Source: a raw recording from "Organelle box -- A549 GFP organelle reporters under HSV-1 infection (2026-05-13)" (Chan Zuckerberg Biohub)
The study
Live A549 human lung adenocarcinoma cells, each well carrying one GFP-tagged organelle marker, are left uninfected or infected with mCherry-tagged herpes simplex virus 1 (HSV-1) at MOI 3 and imaged on a spinning-disk confocal.

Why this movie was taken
It is one of 15 infected fields (well B4) for the VPS35 marker; 9 uninfected fields (well A4) are the control. The collection allows organelle reporters to be compared with and without infection; nobody chose this field for what it shows. Four panels of one field: top left, GFP-VPS35 (retromer / endosomes), maximum projection that may not span the cells' whole depth; top right, label-free phase reconstructed from brightfield, one plane; bottom left, viral mCherry, which reports infected cells, one plane; bottom right, Hoechst (DNA), one plane. 0.352 µm per pixel. Eight frames, every 3 h from 0 to 21 h after virus was added; cells can move, divide or detach unseen between frames. Contrast is fixed, gamma 0.7, and the brightest parts can saturate. Bleaching, drift and focus are not corrected. Fields of one well may overlap and are not independent replicates.

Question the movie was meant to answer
Do the VPS35 signal, cell shape, viral mCherry and nuclear DNA stain change over 21 h after HSV-1 is added, and if so when and in which cells?

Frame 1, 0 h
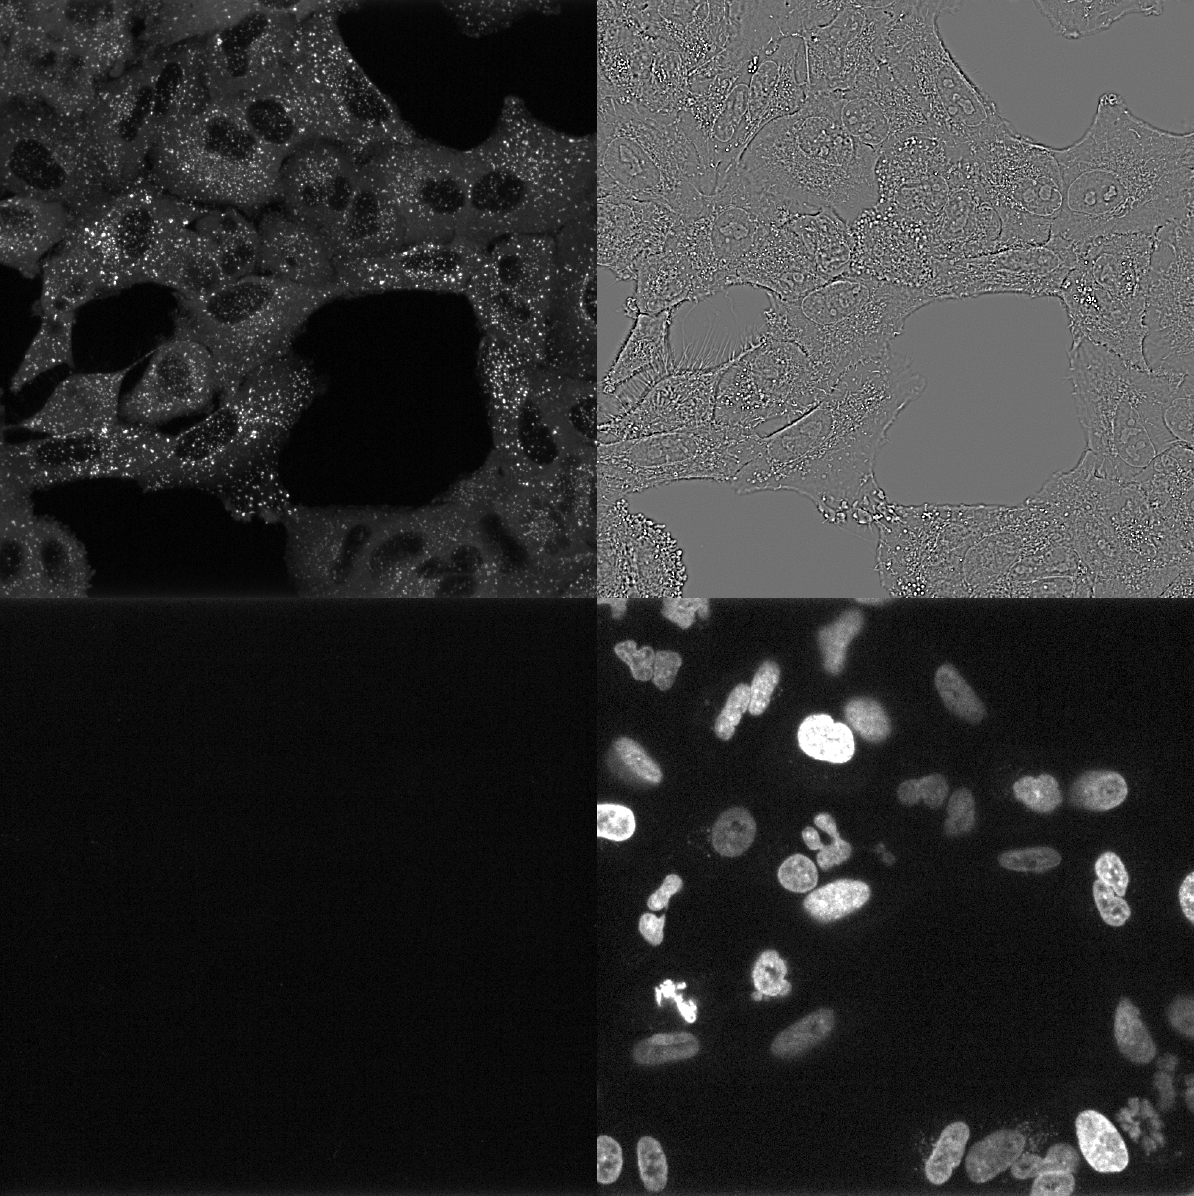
These A549 lung epithelial cells rely on retromer, whose VPS35 subunit forms part of a cargo-selecting complex on endosomes. Retromer pulls receptors out of the path to lysosomes and returns them to the trans-Golgi network or the plasma membrane. VPS35 cycles between cytosol and endosomal membrane, which explains the many GFP-VPS35 puncta over a dim cytoplasmic haze that leaves most nuclei dark. Puncta are scattered to the cell margins, with denser groups in some cells.

HSV-1 delivers its DNA to the nucleus, where it is transcribed, replicated and packaged; capsids then acquire their envelope on cytoplasmic membranes linked to the Golgi and endosomes. The experiment asks whether this disturbs retromer, cell shape and host chromatin. At MOI 3, random delivery would leave about 5% of cells without an infectious particle.

Viral mCherry is at background, as expected before viral gene expression, so entry cannot be judged. The cells are flat and adherent in an incomplete sheet, with nucleoli clear in many nuclei. Several nuclei are already lobed or fragmented, so those shapes are a baseline trait rather than a viral effect. One cell has bright, condensed, irregular DNA and no dark nuclear void in its VPS35 signal, so it is probably in mitosis, although dying chromatin remains possible.

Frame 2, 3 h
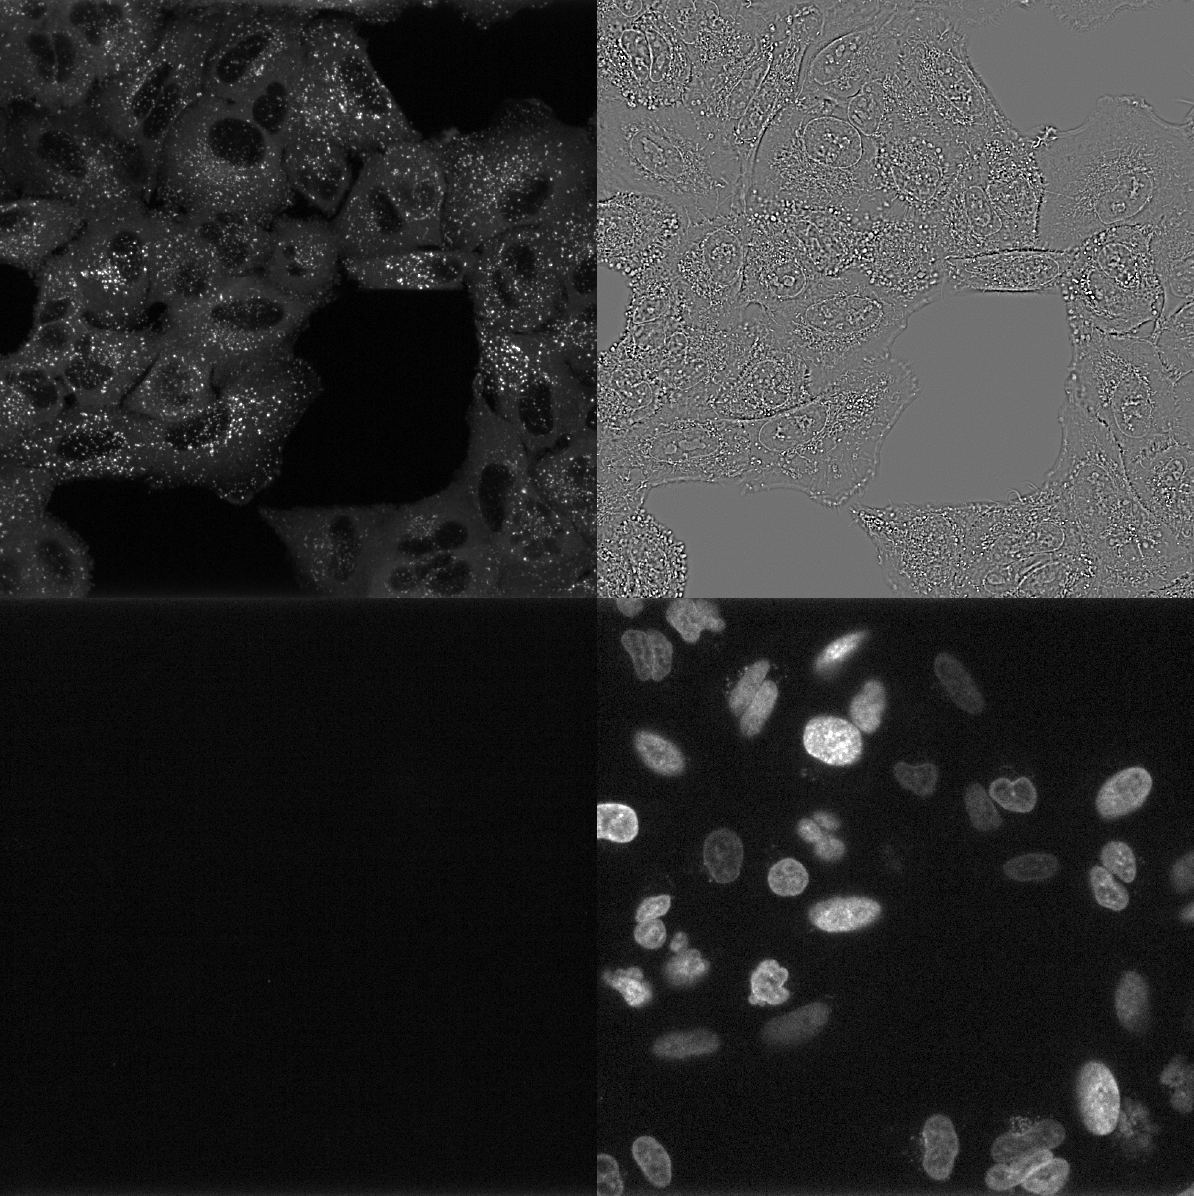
Most of the infected sheet still behaves like ordinary migrating, dividing A549 cells, and viral mCherry has no clear signal above background, but one nucleus may already be remodelled. The bilobed nucleus at the edge of the right-hand group was evenly stained at 0 h and now has a bright Hoechst rim around a dim interior, as a viral replication compartment pushing chromatin outward would produce, although a different optical plane could contribute. In Vero cells compartments coalesce and displace chromatin from about 4 h (PMC6832731), so the tagged product may simply be too scarce to see here.

The cell with condensed DNA probably completed mitosis: its compact chromatin is gone, and two lobed, decondensed nuclei now lie nearby, each within a VPS35-excluded void. This favours division over death, though the split itself fell between frames. Their irregular outlines may reflect uneven chromosome segregation.

Neighbouring cells have spread across the small gap beside them, while the large gaps persist. VPS35 stays punctate, with local clusters as before, so retromer's endosomal pattern shows no field-wide disruption. Hoechst dims in most nuclei, but it falls by a similar fraction in uninfected fields, so that dimming is not viral.

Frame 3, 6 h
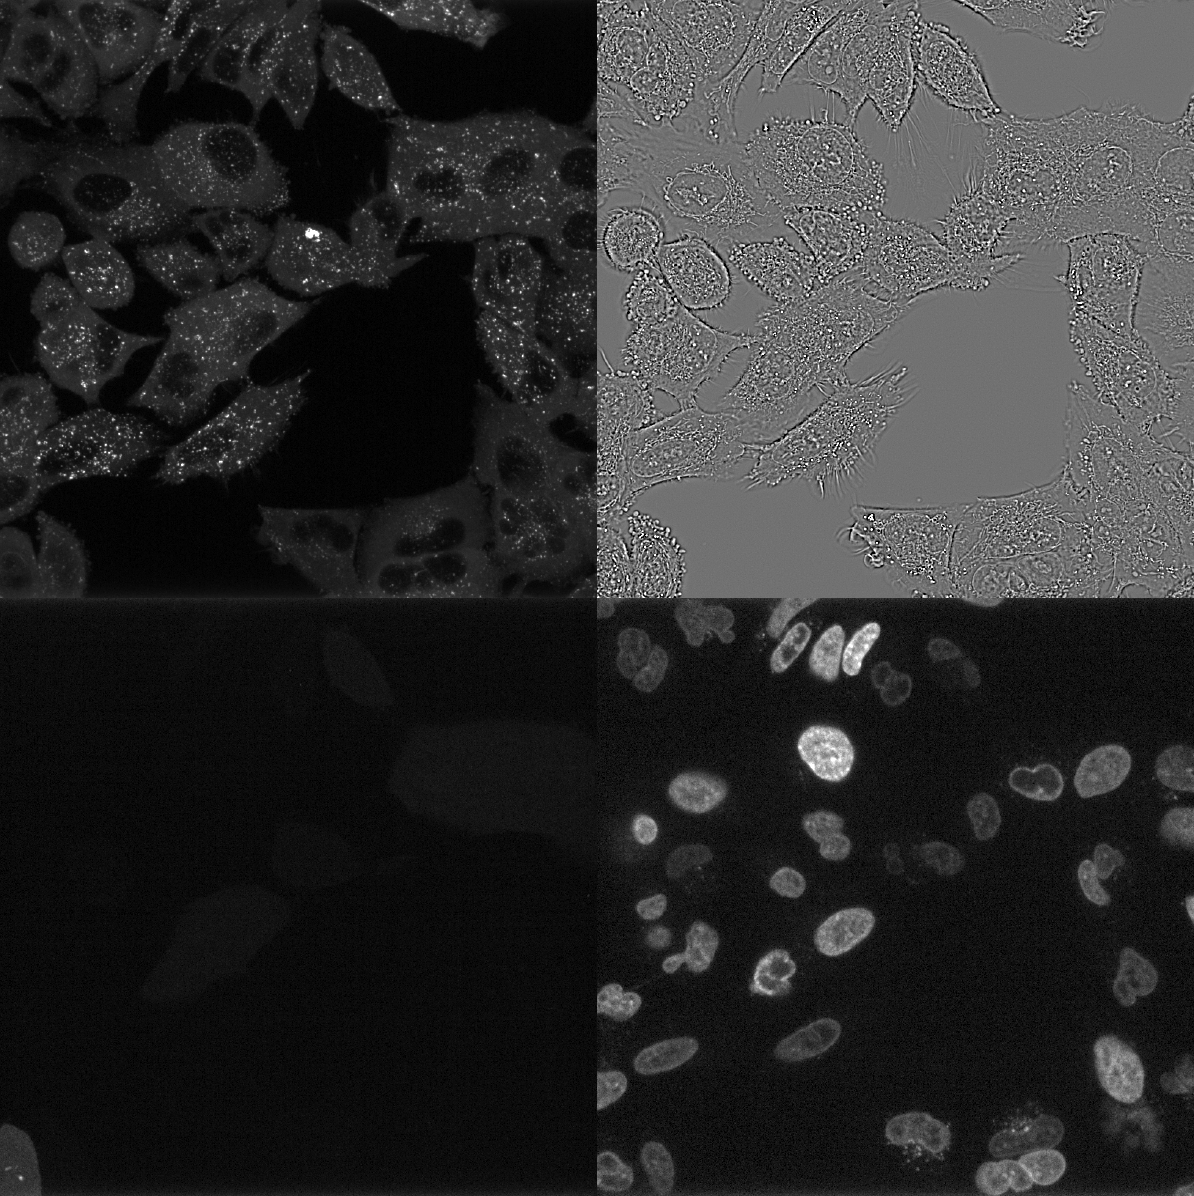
Infection now becomes visible, and some infected cells have probably already fused. Viral mCherry rises faintly and diffusely in a minority of cells and is strongest in one at the lower-left edge, so viral genes are expressed at different speeds. In the right-hand group, the cell with the bilobed nucleus and its neighbour were separated by a clear border at 3 h; they now form one body with near-even mCherry around a rimmed and an evenly stained nucleus. Two cells beside the central gap, also distinct at 3 h, likewise share one mCherry level around a rimmed lobed nucleus and an even oval one. Viral glycoproteins gB, gD and gH/gL can drive such fusion, though tight overlap is possible.

The rims probably reflect growing viral replication compartments pushing host chromatin outward.

The sheet has also begun to come apart. Cells narrow, two at the left round up, and edges trail retraction fibres, implying contraction with residual adhesions. Uninfected sheets keep spreading over this interval. Retraction does not track mCherry closely, as the positive right-hand body stays flat.

VPS35 remains punctate, but puncta thin from about 49 to 34 per 1,000 µm² of cell since 0 h, while uninfected fields hold at 47–50. One faintly mCherry-positive central cell has a very bright VPS35 mass, possibly merged endosomes or an aggregate.

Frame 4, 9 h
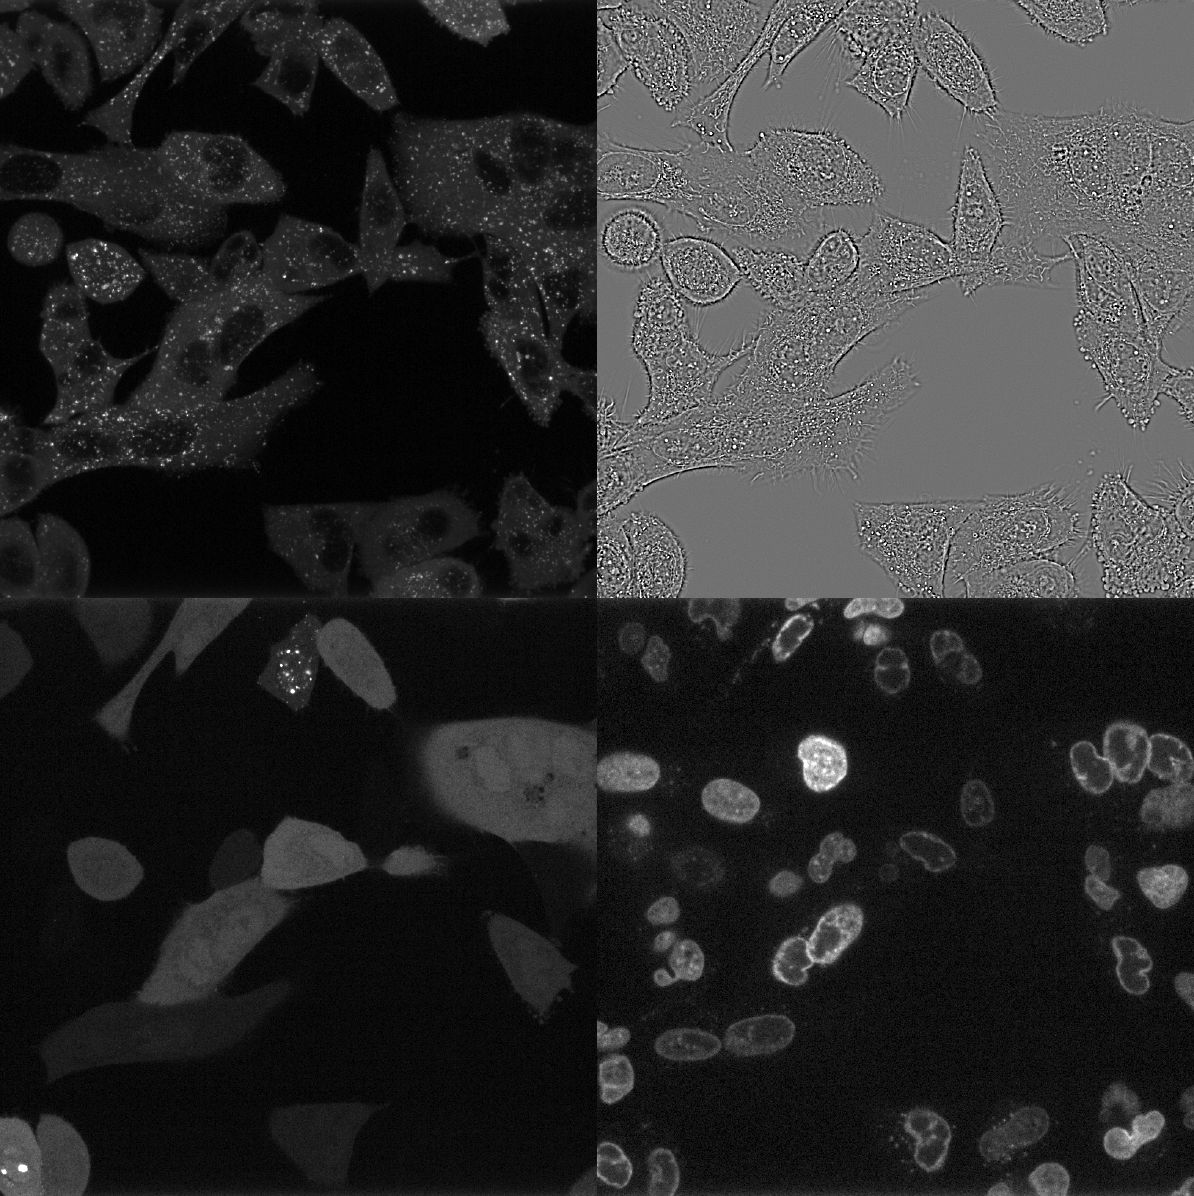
Infection has moved into strong viral expression, and cell fusion is probably extending. mCherry now fills over a dozen cells at differing levels, while the left round cell and the flat upper-left group remain at or barely above background. Many positive cells' nuclei show bright Hoechst rims around dim interiors, strengthening the case for expanding replication compartments. Two cells also have intense mCherry foci over such nuclei, perhaps where tagged viral protein concentrates for replication or assembly.

Below the central gap's first fused body, two cells that a gap still separated at 6 h now share one weakly mCherry-positive body with two adjacent nuclei. In the upper body the two nuclei have been drawn into contact, and the oval one, evenly stained at 6 h, is now rimmed too. In the right-hand group three rimmed nuclei have gathered within continuous mCherry, which is already slightly stronger over nuclei than in the cytoplasm. Viral replication has therefore probably started in nuclei that joined an infected cell, although each may have been infected independently.

VPS35 is still punctate in positive and negative cells, so retromer remains endosomal. The very bright mass has gone, arguing against a lasting aggregate. Retraction is uneven: the lower fused pair has spread.

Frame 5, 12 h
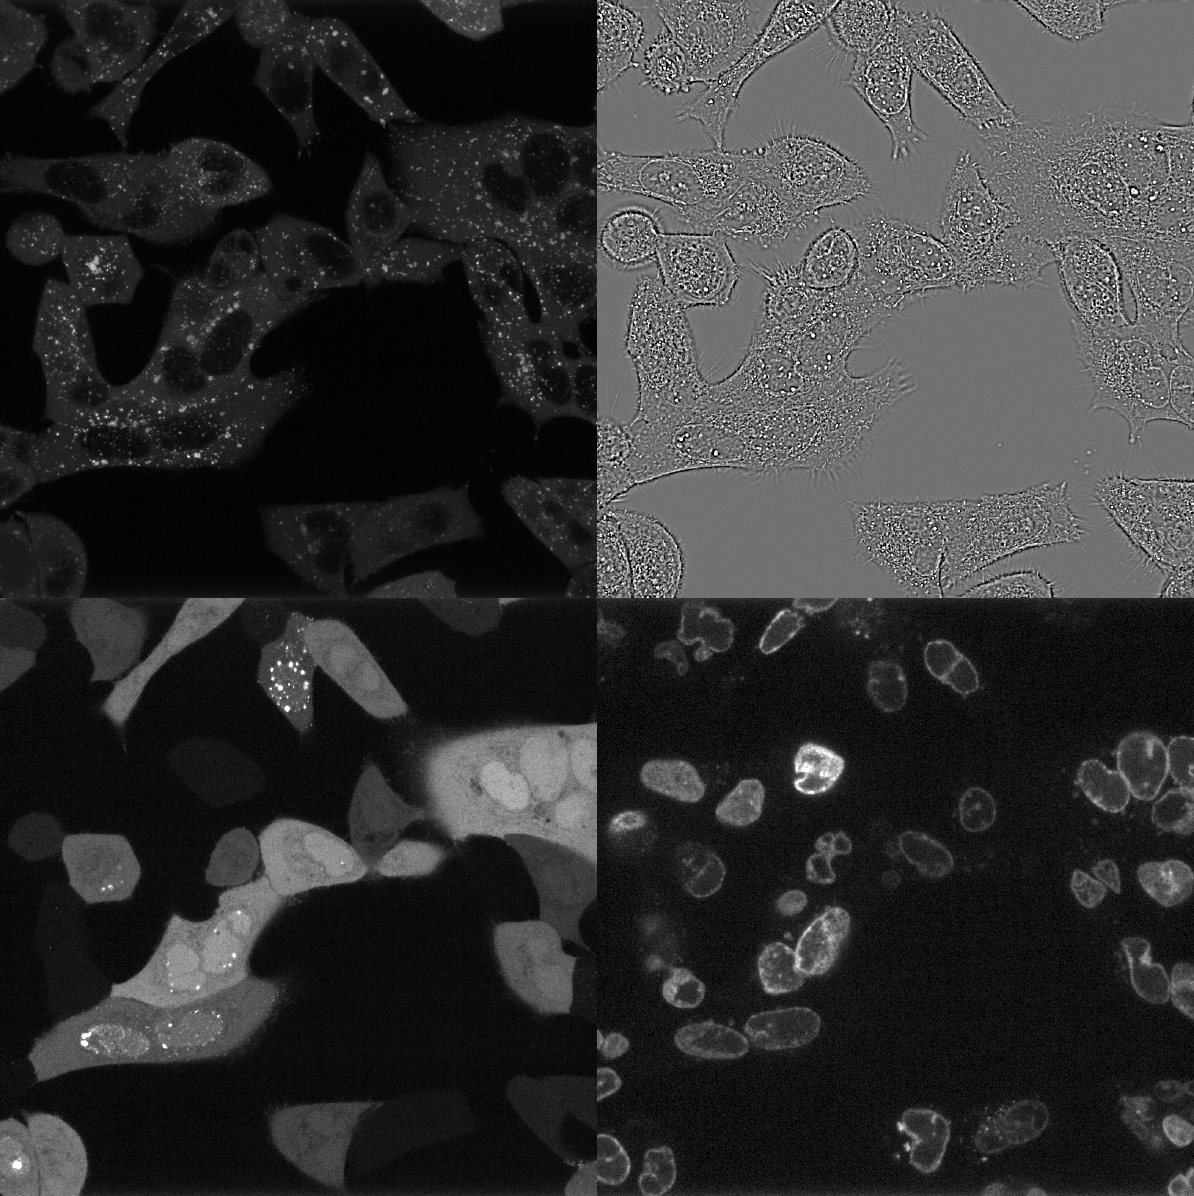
Infection is moving into a later stage in which viral protein builds up inside nuclei. mCherry brightens in most positive cells and over nuclei of the right-hand group rises to about 1.25 times the cytoplasm, through nuclear import or because cleared nuclei leave more room for diffusible protein. Bright foci have appeared along nuclear margins in both central fused bodies, and the speckled upper cell has gained more. If the tag is on a capsid protein, these could be assembly sites, but aggregation is possible. Foci do not follow overall expression: the bright right-hand group lacks them, although its continuous mCherry now encloses at least four nuclei, supporting fusion.

The left round cell, the left elongated strip and one upper-left flat cell are now faintly positive, through slow primary infection or spread. One nucleus in the strip already has a large dark interior with chromatin pushed aside, so compartments can precede strong mCherry. The upper-left flat cell's bright nucleus also has dark patches, while its two mCherry-negative neighbours keep evenly stained chromatin.

VPS35 gathers near nuclei in the fused bodies and forms a bright cluster in the left cell that has re-spread, so rounding was reversible there. Across the field puncta have thinned to about 30 per 1,000 µm², against 46–50 in uninfected fields, so endosomal retromer is being reduced as well as repositioned.

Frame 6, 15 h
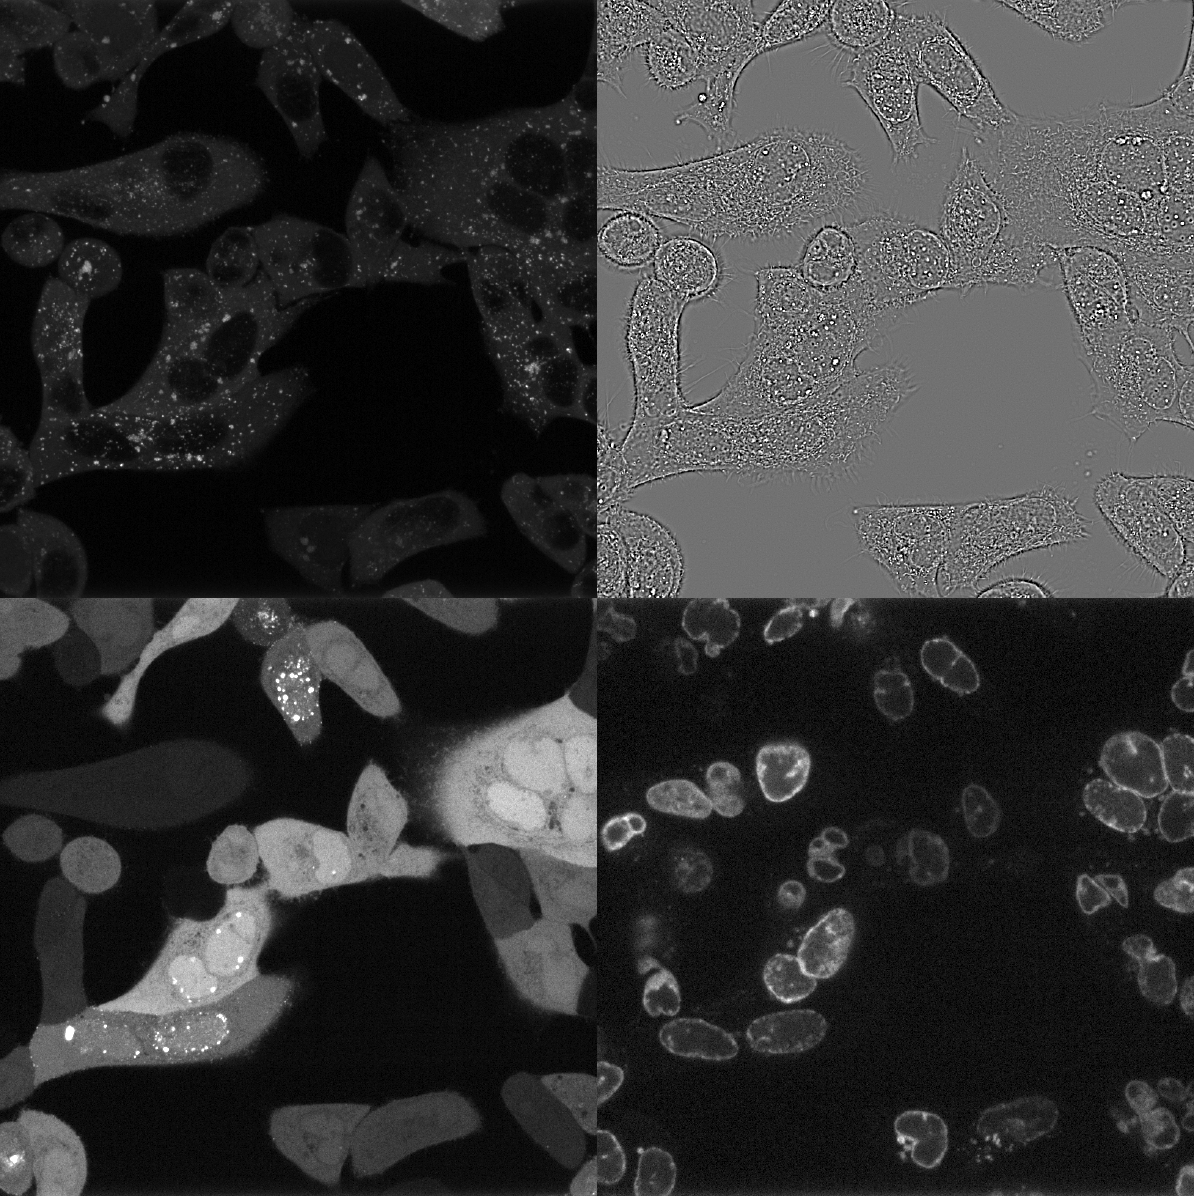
Infection is spreading through the sheet, and cell fusion is probably extending as well. The upper-left flat group, where only one cell was faintly mCherry-positive at 12 h, is now a continuous body with even, weak mCherry around three nuclei. Cytoplasmic mixing explains this better than three cells starting expression at matching levels, though their boundary was not seen opening. The dim triangular cell near the right-hand group has also brightened to nearly match the strip beside it, through fusion or its own expression.

The left elongated strip, which contains two differing nuclei, brightens further, but a small cell beside the upper fused body is barely above background. Foci enlarge along that body's nuclear margins, sharpen around the lower body's right nucleus and appear in the round cell at the top. In the speckled upper cell some now lie just outside the nucleus; if the tag is on a structural protein, this fits particles leaving for cytoplasmic envelopment, but aggregates remain possible. Foci disappear from the left cell that had re-spread and has now rounded again, so its recovery was temporary; a focal shift could hide them.

VPS35 remains punctate, but both puncta and cytosolic haze are dimmer. The haze has lost about two-fifths of its 0 h level, roughly twice the loss in uninfected fields, so redistribution into cytosol alone cannot explain the change.

